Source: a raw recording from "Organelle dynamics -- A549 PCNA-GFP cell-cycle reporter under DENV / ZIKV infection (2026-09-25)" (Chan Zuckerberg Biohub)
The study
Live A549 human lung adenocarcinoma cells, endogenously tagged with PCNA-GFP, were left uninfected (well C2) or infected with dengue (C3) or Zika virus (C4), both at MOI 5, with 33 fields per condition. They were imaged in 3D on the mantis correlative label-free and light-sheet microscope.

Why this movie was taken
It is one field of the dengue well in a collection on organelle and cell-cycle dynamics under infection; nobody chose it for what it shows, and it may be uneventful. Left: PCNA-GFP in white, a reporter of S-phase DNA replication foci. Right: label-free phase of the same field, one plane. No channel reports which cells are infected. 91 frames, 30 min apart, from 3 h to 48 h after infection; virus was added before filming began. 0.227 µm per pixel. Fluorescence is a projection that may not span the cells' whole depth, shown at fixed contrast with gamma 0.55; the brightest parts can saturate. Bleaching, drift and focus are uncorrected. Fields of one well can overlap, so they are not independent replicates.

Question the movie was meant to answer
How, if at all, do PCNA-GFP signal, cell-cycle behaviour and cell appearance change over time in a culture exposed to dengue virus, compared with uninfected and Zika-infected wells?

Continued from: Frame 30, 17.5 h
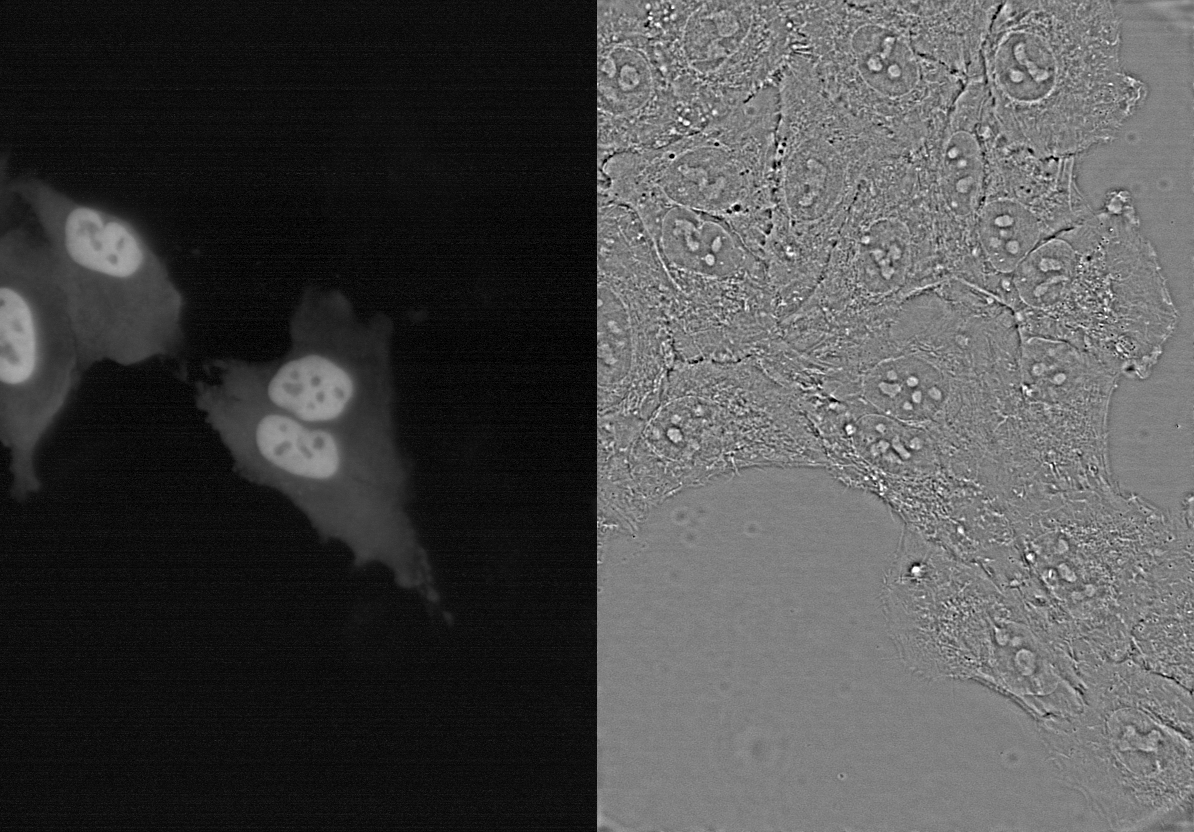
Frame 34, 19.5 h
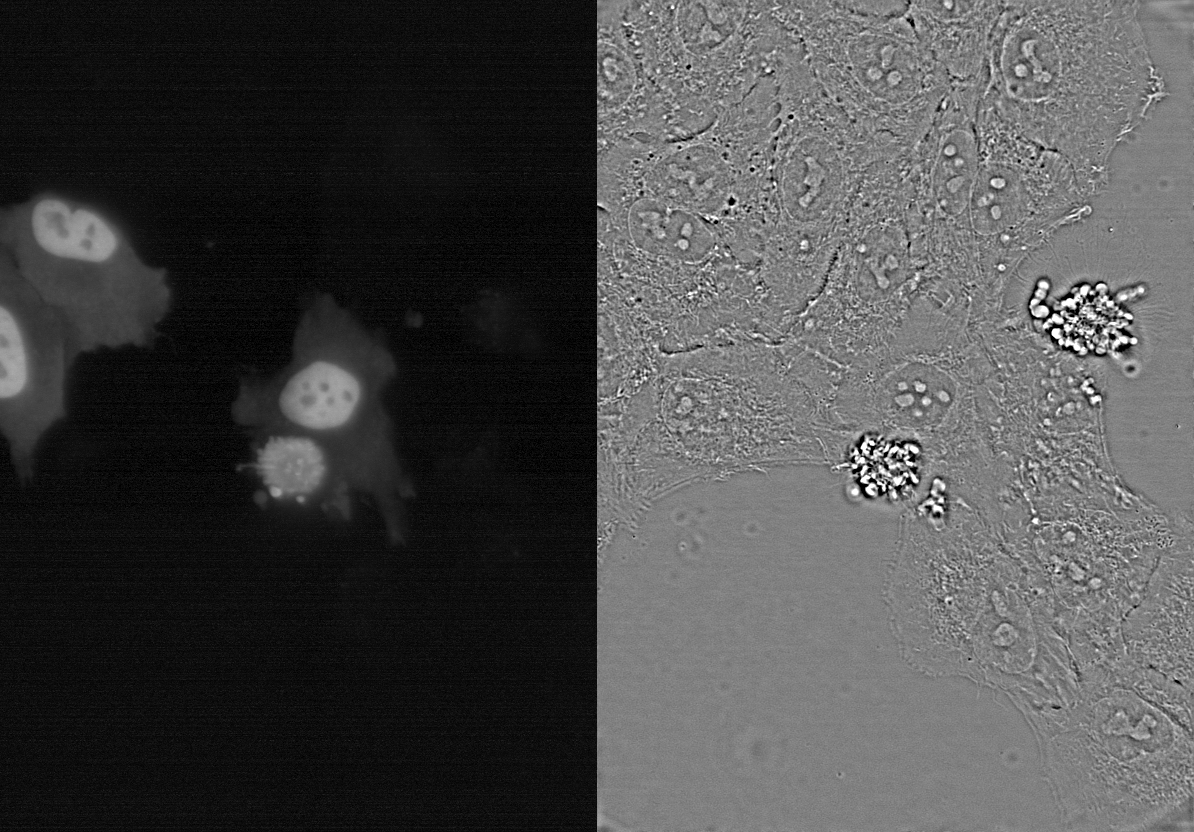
Two cells now die abruptly, the first clear deaths in this field. The lower PCNA-positive sister is flat at 18 h, but by 18.5 h it has contracted into a blebbing mass with a compact, bright nucleus. By 19 h PCNA-GFP is spread through the cell and its blebs, so nuclear confinement has failed. Rapid shrinkage, blebbing and retained protein favour apoptosis over early lysis, probably through caspase-driven contraction and nuclear breakdown. Mitosis is unlikely only 6.5 h after division, with no preceding S-phase foci. A PCNA-dark cell at the sheet's right edge collapses similarly by 19 h, leaving retraction fibres.

The upper sister keeps an intact nucleus and spread cytoplasm, so the two were probably separate cells; this weakens the furrow-regression idea at 17.5 h. It and the older pair still show no replication foci.

Dengue-induced death is plausible in other work, but spontaneous death or light stress remains possible, and most neighbours look healthy.

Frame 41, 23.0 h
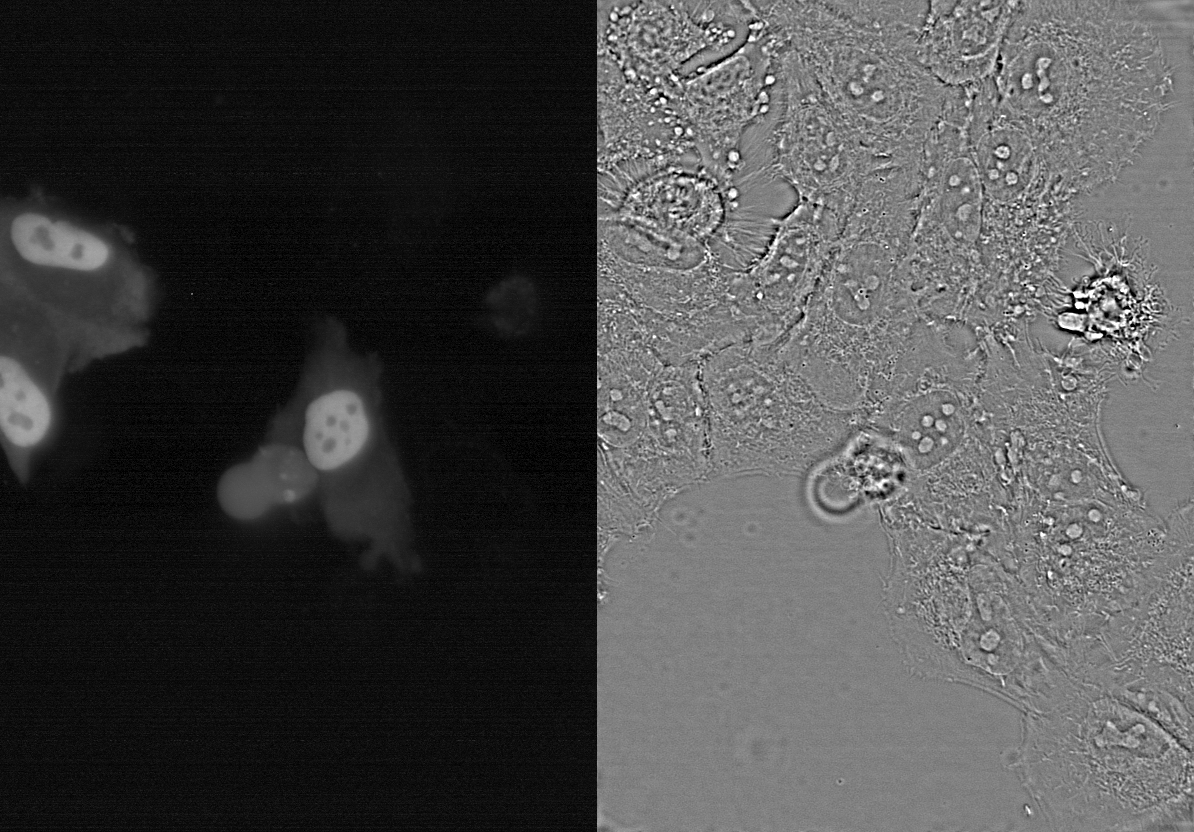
The dying PCNA-positive sister moves from active blebbing to terminal swelling, while division continues in the PCNA-dark cells around it. Its many small blebs merge into a smoother body by 21 h, and from 22 h one large bulge balloons out beside a dense remnant. This suggests that its cortex and ion control are failing, probably as secondary necrosis after apoptosis. PCNA-GFP fills the bulge but is dimmer, so dilution or leakage is possible without complete rupture. The dead cell at the right edge stays condensed.

Dark cells divide in a burst. Beside the dying sister, one contracts on retraction fibres at 20.5 h, then reflattens into apparent daughters separated by a seam. Another, within the sheet, is a sphere at 21.5 h, two flattening bodies by 22 h and two nucleated cells by 22.5 h. Near the upper left a third rounds at 22 h, becoming two bodies by 22.5 h, and a fourth is rounded at 23 h, probably in mitosis.

The three surviving PCNA-positive daughters still lack foci 11 to 12 hours after division; a long but ordinary G1 remains as plausible as arrest.

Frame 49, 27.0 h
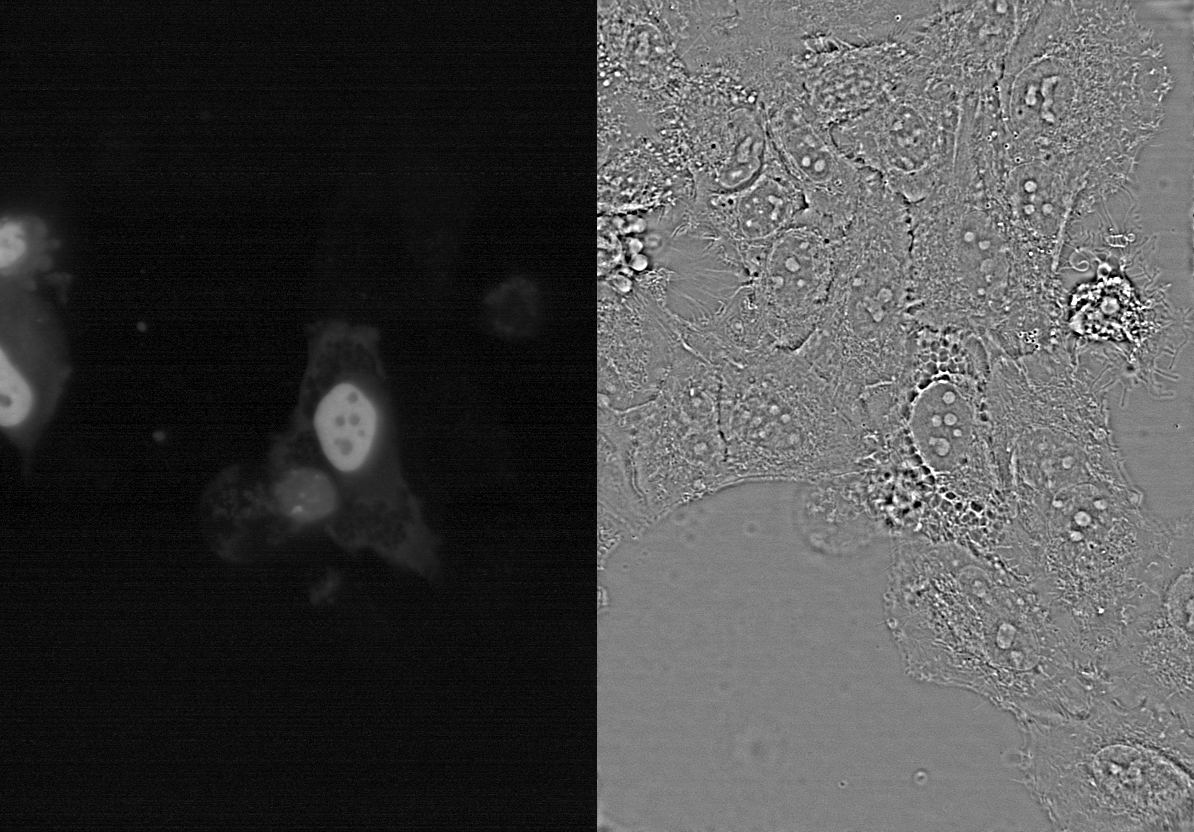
The surviving lower PCNA-positive sister comes under clear stress: its cytoplasm looks ordinary at 25.5 h, but by 26.5 h large vacuoles crowd around its nucleus. They exclude PCNA-GFP, leaving dark holes in the cytoplasm, while the nuclear signal stays confined and free of foci. Swollen ER or endosomes would fit; flavivirus-linked vacuoles are known from Zika-infected neural progenitors (PMC9555206), but uptake of fluid or debris from its dying sister could also explain it.

That sister's bulge enlarges and fades from 25 h, then becomes faint and ragged by 26.5 h, probably through membrane rupture and leakage. Its compact remnant retains PCNA-GFP.

The upper daughter of the older pair is spread at 26.5 h but by 27 h has collapsed into a blebbing body with retraction fibres. About 16 h after division, without observed S-phase foci, apoptosis is likelier than mitosis. The gaps in its margin at 24.5 h had largely closed by 25.5 h, so they may be unrelated.

PCNA-dark cells keep dividing meanwhile. The one rounded at 23 h becomes two blebbing, flattening bodies by 23.5 h, and another near the sheet's top edge is a pair of round, blebbing daughters at 26 h that have respread by 27 h.

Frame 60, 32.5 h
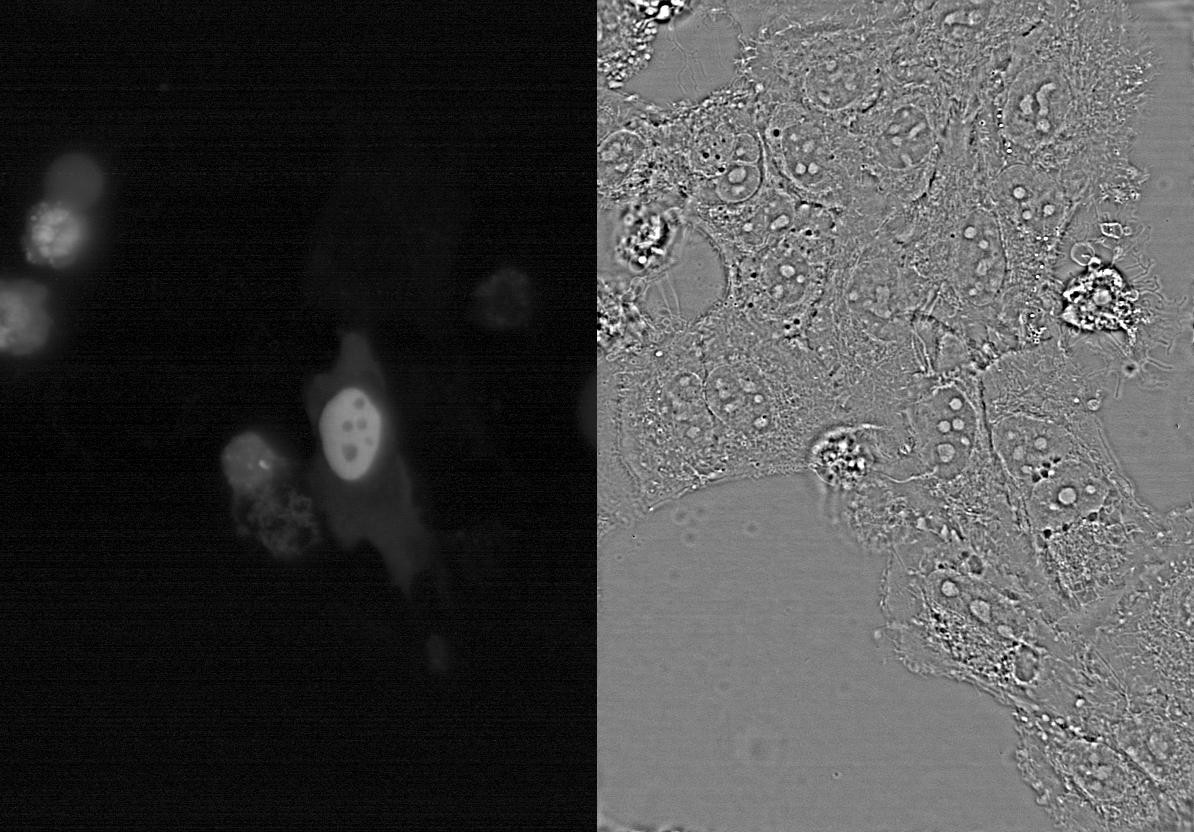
The surviving lower PCNA-positive sister recovers from its vacuolation. Large vacuoles still ring its nucleus at 29 h, thin out by 30 h and are gone by 31 h, with PCNA-GFP filling the cytoplasm evenly again. This reversal weakens any reading of terminal cytopathic damage; swollen endosomes being processed, or ER swelling that resolved, both fit. Its nucleus still lacks foci about 20 hours after division, so a prolonged G1 or arrest is now more plausible, with no cause shown.

The collapsed PCNA-positive cell at the left edge rounds up, then balloons from 31.5 h, repeating the earlier death sequence. Its bright PCNA-GFP clumps probably reflect condensing or fragmenting nuclear contents, not replication foci. Its neighbour, probably its sister, is spread at 28 h but contracted by 28.5 h, likely dying too.

Vacuolation is not confined to tagged cells: a PCNA-dark cell near that dying pair fills with small vacuoles at 29 h and largely clears them by 30.5 h, and one at the lower edge vacuolates from about 30 h. Dark cells also still cycle. At the sheet's lower corner a sphere with a metaphase plate at 28.5 h becomes two blebbing bodies by 29 h. It appears to be a daughter of the cell that divided there at 5.5 h, implying a full cycle of about 23 hours.

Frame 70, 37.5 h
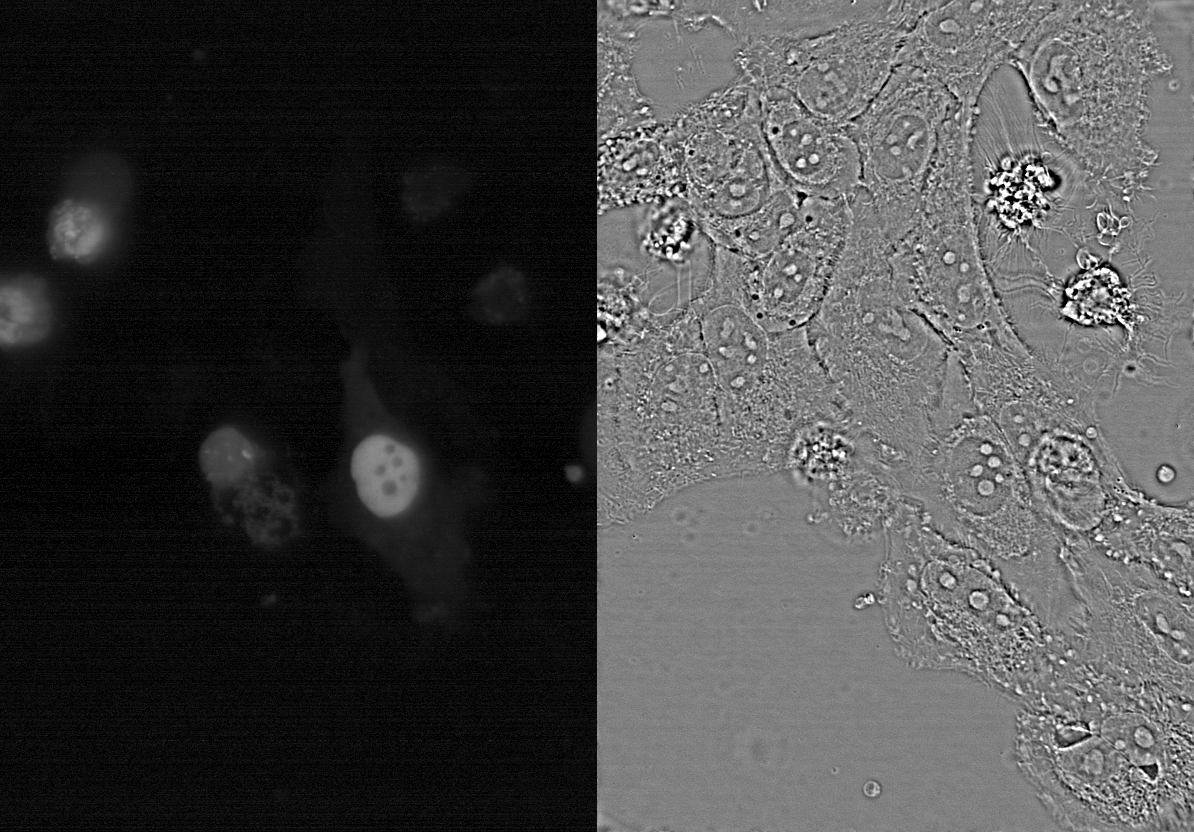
Cell death reaches another part of the sheet, while other cells recover or divide. A PCNA-dark cell near the earlier right-edge death is spread at 33.5 h but collapses into blebs and retraction fibres by 34 h. It stays compact through 37.5 h without respreading, favouring apoptosis over mitosis, and leaves a gap that its neighbours have not closed. Its faint new signal could be concentrated autofluorescence or very low tag expression. At the sheet's right border another dark cell contracts at 34 h, is a sphere on retraction fibres at 34.5 h and reflattens with a blebbing margin by 35 h, probably a division.

The surviving PCNA-positive sister stays spread and shifts beside its neighbours, but its nucleus still has no foci about 25 hours after division, strengthening the case for prolonged G1 or arrest. The lower-edge cell has cleared its large vacuoles by 33.5 h. A dark cell beside the sister carries vacuoles from 32.5 h and loses them by 35 h, but between 36 and 36.5 h a smooth-bounded body with folded contents replaces its nucleus, so it is probably collapsing itself; an engulfed cell remains possible.

At the left edge, the dead cell's balloon dims while its remnant keeps PCNA-GFP, consistent with leakage of soluble protein.

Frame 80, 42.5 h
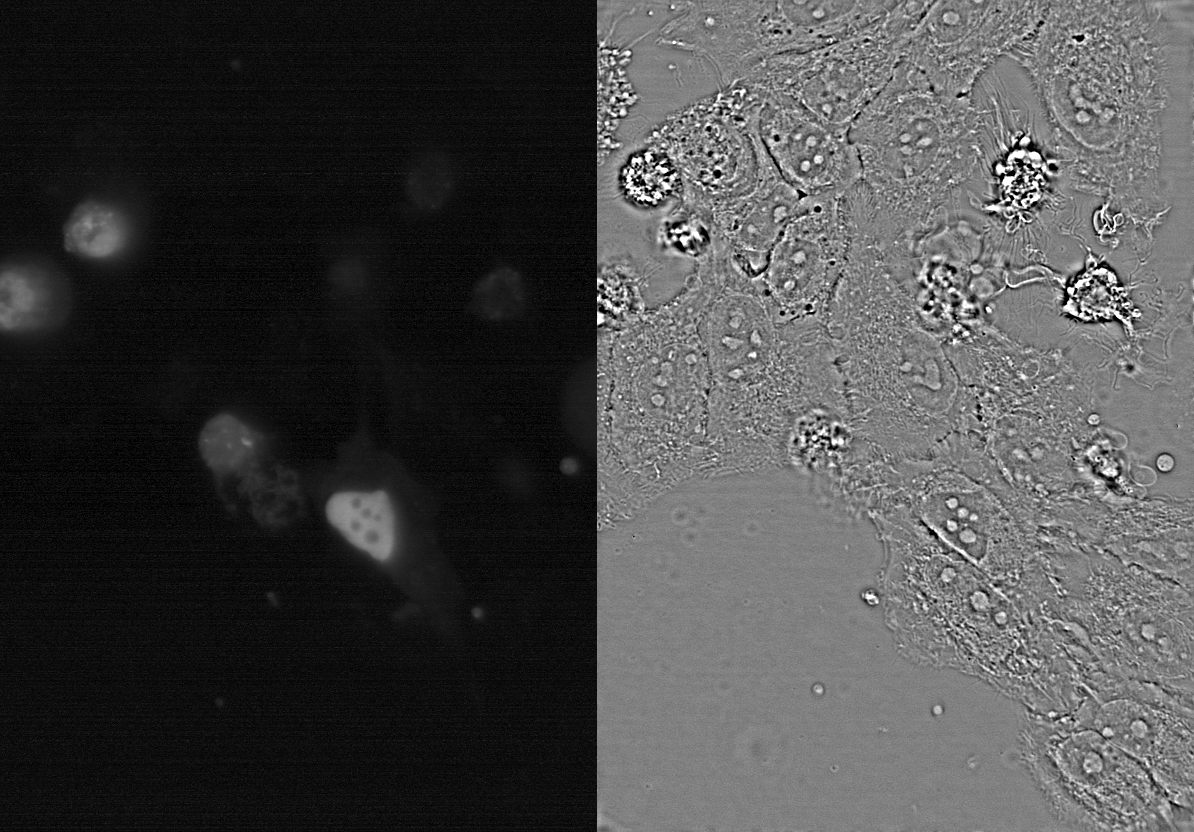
Death spreads further along the gap in the sheet. The elongated, nearly PCNA-dark cell lining it is still spread at 38.5 h, but by 39 h has torn back into a blebbing mass on retraction fibres. It then breaks into a granular cluster and by 42.5 h carries pale bulges around a dense remnant, repeating the apoptosis-then-swelling sequence. Its faint haze could again be autofluorescence or weak tag expression. Surrounding cells occupy part of the vacated space.

The folded body near the PCNA-positive sister shrinks to a compact granular remnant, supporting death of that cell. A granular dark cell near the upper left contracts with coarse blebs at 42 h and is round by 42.5 h; mitosis and death remain open.

The sister shifts toward the sheet's free edge while its nucleus changes from oval to angular and its projected area falls from about 200 to 160 µm², probably under cytoskeletal tension or neighbour pressure. PCNA-GFP stays nuclear and even around nucleoli at nearly constant brightness, so about 30 hours after division it has still shown no S phase. Gradual loss of tagged PCNA marks quiescence in several cell types but not in HeLa (PMC5464964), so steady signal does not exclude arrest. Dengue's role remains unproven without an infection marker.

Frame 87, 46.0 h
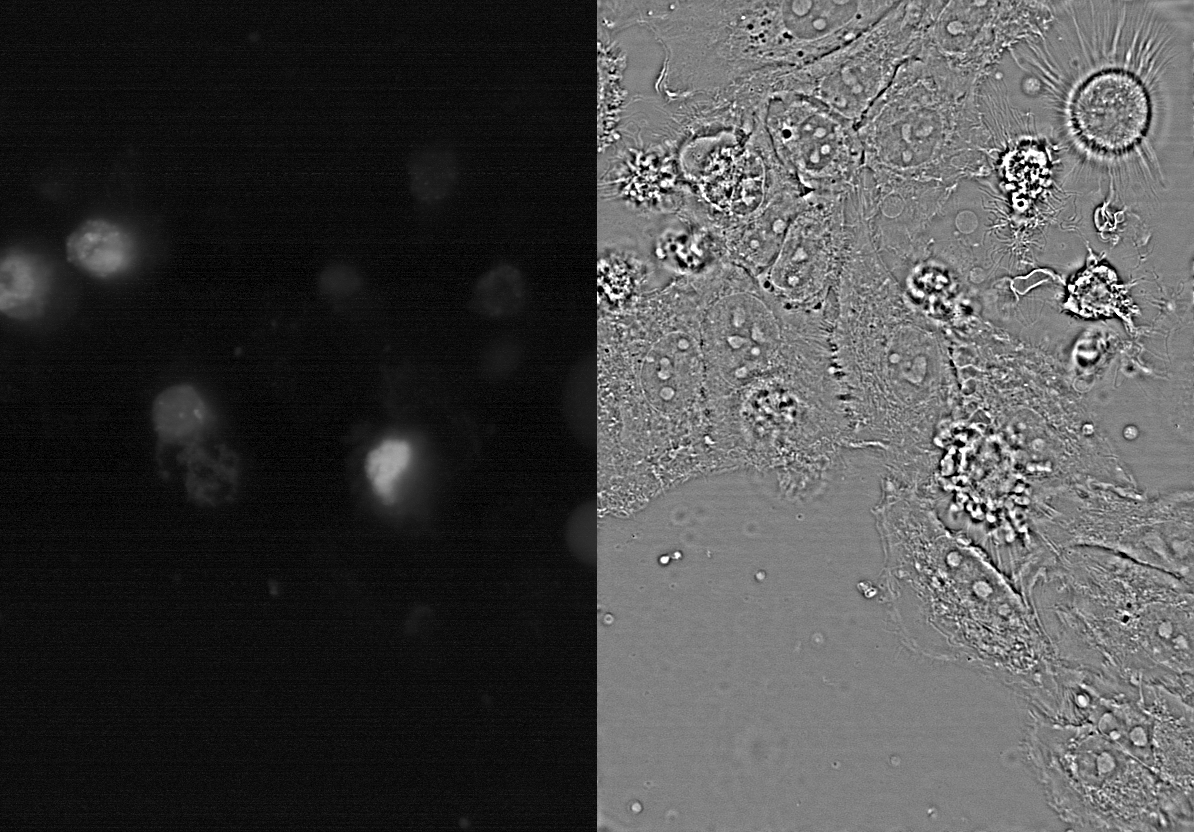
The surviving PCNA-positive sister dies within half an hour, about 34 hours after division and without ever showing replication foci. At 45.5 h it is still spread, with even nuclear PCNA-GFP around dark nucleoli; by 46 h it is a blebbing mass with a compact, bright nucleus whose nucleolar gaps are gone. This matches its sister's collapse and favours apoptosis over mitosis. A beaded border along its upper process from about 45 h may reflect earlier local retraction or vacuolation. Recovery from vacuolation thus did not ensure survival, though the long delay leaves any link open.

The dark cell that rounded near the upper left becomes ragged without dividing, so death is now likelier. Its granular neighbour contracts by 43 h into folded contents within a clear rim and never respreads, probably also dying.

By contrast, a large, PCNA-dark cell at the upper right rounds into a smooth sphere on retraction fibres at 46 h, probably entering mitosis, although no plate is visible. Some cells may therefore still cycle.

